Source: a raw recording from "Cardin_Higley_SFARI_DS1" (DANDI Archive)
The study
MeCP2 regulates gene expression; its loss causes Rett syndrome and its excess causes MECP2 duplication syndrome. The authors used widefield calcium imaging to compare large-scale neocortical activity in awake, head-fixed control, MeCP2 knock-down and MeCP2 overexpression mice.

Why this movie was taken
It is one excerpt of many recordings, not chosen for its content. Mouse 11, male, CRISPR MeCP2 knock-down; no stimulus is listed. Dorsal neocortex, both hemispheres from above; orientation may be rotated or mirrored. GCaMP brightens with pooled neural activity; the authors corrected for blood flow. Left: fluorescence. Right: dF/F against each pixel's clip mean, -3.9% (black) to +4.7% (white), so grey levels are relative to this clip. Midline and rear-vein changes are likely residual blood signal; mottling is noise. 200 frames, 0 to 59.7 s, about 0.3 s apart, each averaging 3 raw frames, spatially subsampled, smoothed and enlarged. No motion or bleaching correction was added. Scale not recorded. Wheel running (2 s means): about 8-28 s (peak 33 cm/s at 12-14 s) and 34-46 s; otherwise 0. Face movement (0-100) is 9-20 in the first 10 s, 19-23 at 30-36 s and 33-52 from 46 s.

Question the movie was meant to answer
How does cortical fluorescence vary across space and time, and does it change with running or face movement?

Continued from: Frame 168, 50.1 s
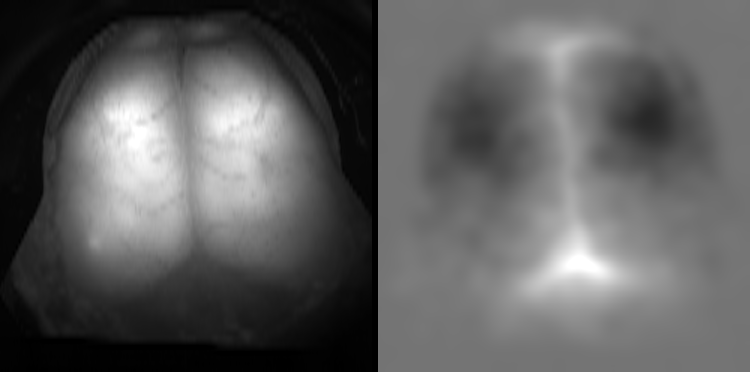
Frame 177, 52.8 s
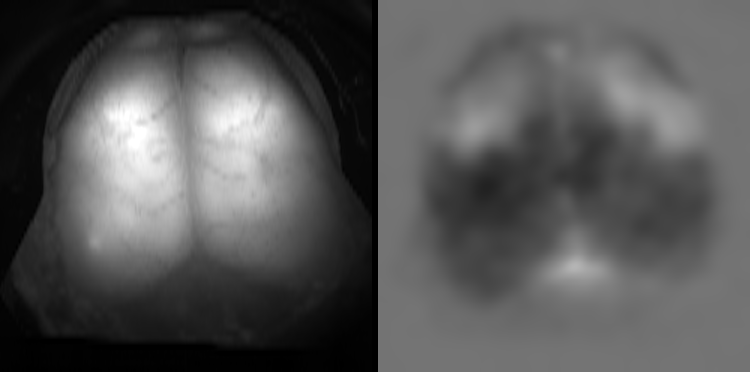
Anterolateral cortex becomes active again on both sides while the mouse is still, and the rest of the dorsal cortex falls quiet around it. The earlier anterolateral lows vanish by 51.0 s, when nearly the whole surface is slightly raised, but the sinus and rear vein are then at their brightest, so blood signal or brain movement probably inflates that rise. Most cortex slips below its clip average by 51.6-51.9 s. A frontal-to-anterolateral band then rises within 0.3 s, by 52.2 s, and persists at 52.8 s as central and posterior areas drop sharply.

This front-back split followed both run endings, but here it appears about 6 s after running, so stopping is not required, as I had implied. Face, mouth or forelimb activity during the strong face movement is a likelier common driver. Central and posterior areas probably lose shared or limb-related input. Fading sinus brightness suggests blood signal deepens their fall, but it cannot readily explain the raised lateral band.

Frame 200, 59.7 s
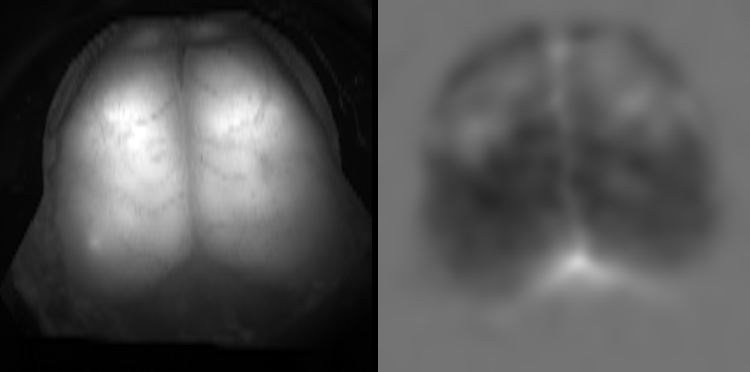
The still mouse's cortex sits mostly below its clip average and keeps shifting between two opposed patterns: anterolateral cortex higher than quiet central and posterior areas, and the reverse. The anterolateral lead of 52.8 s is gone by 53.4-54.0 s, then returns at 54.6 s as a small rise in one hemisphere only. By 55.2 s that rise is back near average and the contrast persists because central and posterior cortex has fallen very low. At 56.1 s the balance reverses, with anterolateral areas low on both sides and posterior cortex closer to average; it reverses again at 58.5 s, with medial central and posterior cortex slightly raised. By 59.7 s anterolateral cortex leads once more, but only by returning near average while the rest falls.

Intermittent face, mouth or forelimb movements could drive the anterolateral phases, but face movement stays at 40-52 through both patterns, so the averaged signal cannot confirm this. Changing arousal or competition between networks could also contribute. Anterolateral lows follow the 52.2 and 54.6 s rises by only about 1.5 s, a lag that also fits local vessel dilation.

The rear vein stays bright through both patterns, so it explains the reversals poorly, but may inflate the 58.5 s posterior rise. Uncorrected bleaching may slightly lower late levels. Activity thus tracks neither running nor face movement simply, and one mouse cannot assign this to MeCP2 loss.

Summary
Cortical neurons in the two hemispheres share thalamic, neuromodulatory and callosal input, so GCaMP signals usually rise and fall together, while limb, visual and face-related drive probably adds regional patterns. At rest (0-6 s) the cortex fluctuated, with paired central patches, probably limb sensorimotor cortex, often lowest. Around the first run, central, posterior and lateral cortex rose together by 9.6 s, the central patches led at 10.2 s, and a shared surge peaked at 12.6 s; lows still occurred mid-run (18.0-18.3 s). As running ended, anterolateral cortex burst on both sides at 27.6 s while central and posterior cortex fell, followed by a deep low until about 32 s. The second run brought a posterior surge (35.7 s), a central lead (36.6-37.5 s), a broad active state (44.1-46.2 s) and another anterolateral burst (46.8-47.4 s), stronger in the opposite hemisphere. The still mouse then shifted between anterolateral-led and central-posterior-led patterns until 59.7 s, mostly below average. Residual blood signal or brain movement probably exaggerated several swings.

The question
The movie answers this partly. Fluorescence clearly varies across space and time: matching areas of the two hemispheres move together (r at least 0.94), yet regions change within 0.3-1 s and opposite front-back patterns appear at 30.6 and 47.4 s. Activity rises with running: across 2 s means, pooled cortex follows wheel speed (r = 0.70), most closely in the central patches (r = 0.77). This is mainly rest against running, because within running the link is weaker (r = 0.42): activity drops at 13.2 s near top speed and stays near average at 40-42 s, the second run's fastest period. Pooled cortex hardly follows face movement (r = 0.13). The anterolateral bursts at 27.6 and 46.8 s came with raised face movement (34 and 49), and the second ended as it fell to 33, but lows also occur during strong face movement (56.1 and 58.5 s). The rear vein follows face movement far more closely (r = 0.85), so face-linked changes need special caution about blood signal. Two runs and averaged behaviour prevent causal claims, and one knock-down mouse cannot show an effect of MeCP2.

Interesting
First, anterolateral cortex became active while central and posterior cortex fell, at both run endings and again at rest (52.2 s, weakly at 54.6 s). This could mark face, mouth or forelimb actions, stopping itself, or competing networks; in other mice anterior motor cortex brightens as spontaneous walking ends (PMC10120783). I am fairly sure of the pattern in this clip, unsure of its cause, and another recording of this mouse shows a brief stop with a central low but no such burst. Frame-rate face and paw video, then silencing anterolateral cortex, would test it.

Second, frontal cortex lagged behind rear cortex at both run onsets, and at one more in another recording of this mouse. Posterior cortex clearly led the central patches only at the second run. Arousal or visual feedback preceding motor-related drive could explain this; confidence is moderate for the frontal lag and low for a posterior lead. Aligning many run onsets at full frame rate, in light and darkness, would test it.

Third, anterolateral lows followed anterolateral activity, but at varying delays: about 3-4 s after the run-end bursts (30.6-31.8 and 49.8 s) and about 1.5 s after the rises at rest (53.4-53.7 and 56.1 s). This could be neuronal adaptation, inhibition, lost drive or local vessel dilation, which lags activity by 1-2 s in other mice (PMC7758068). I am moderately sure of the sequence, not the mechanism. Electrical recordings with calcium-independent reflectance imaging would separate them.

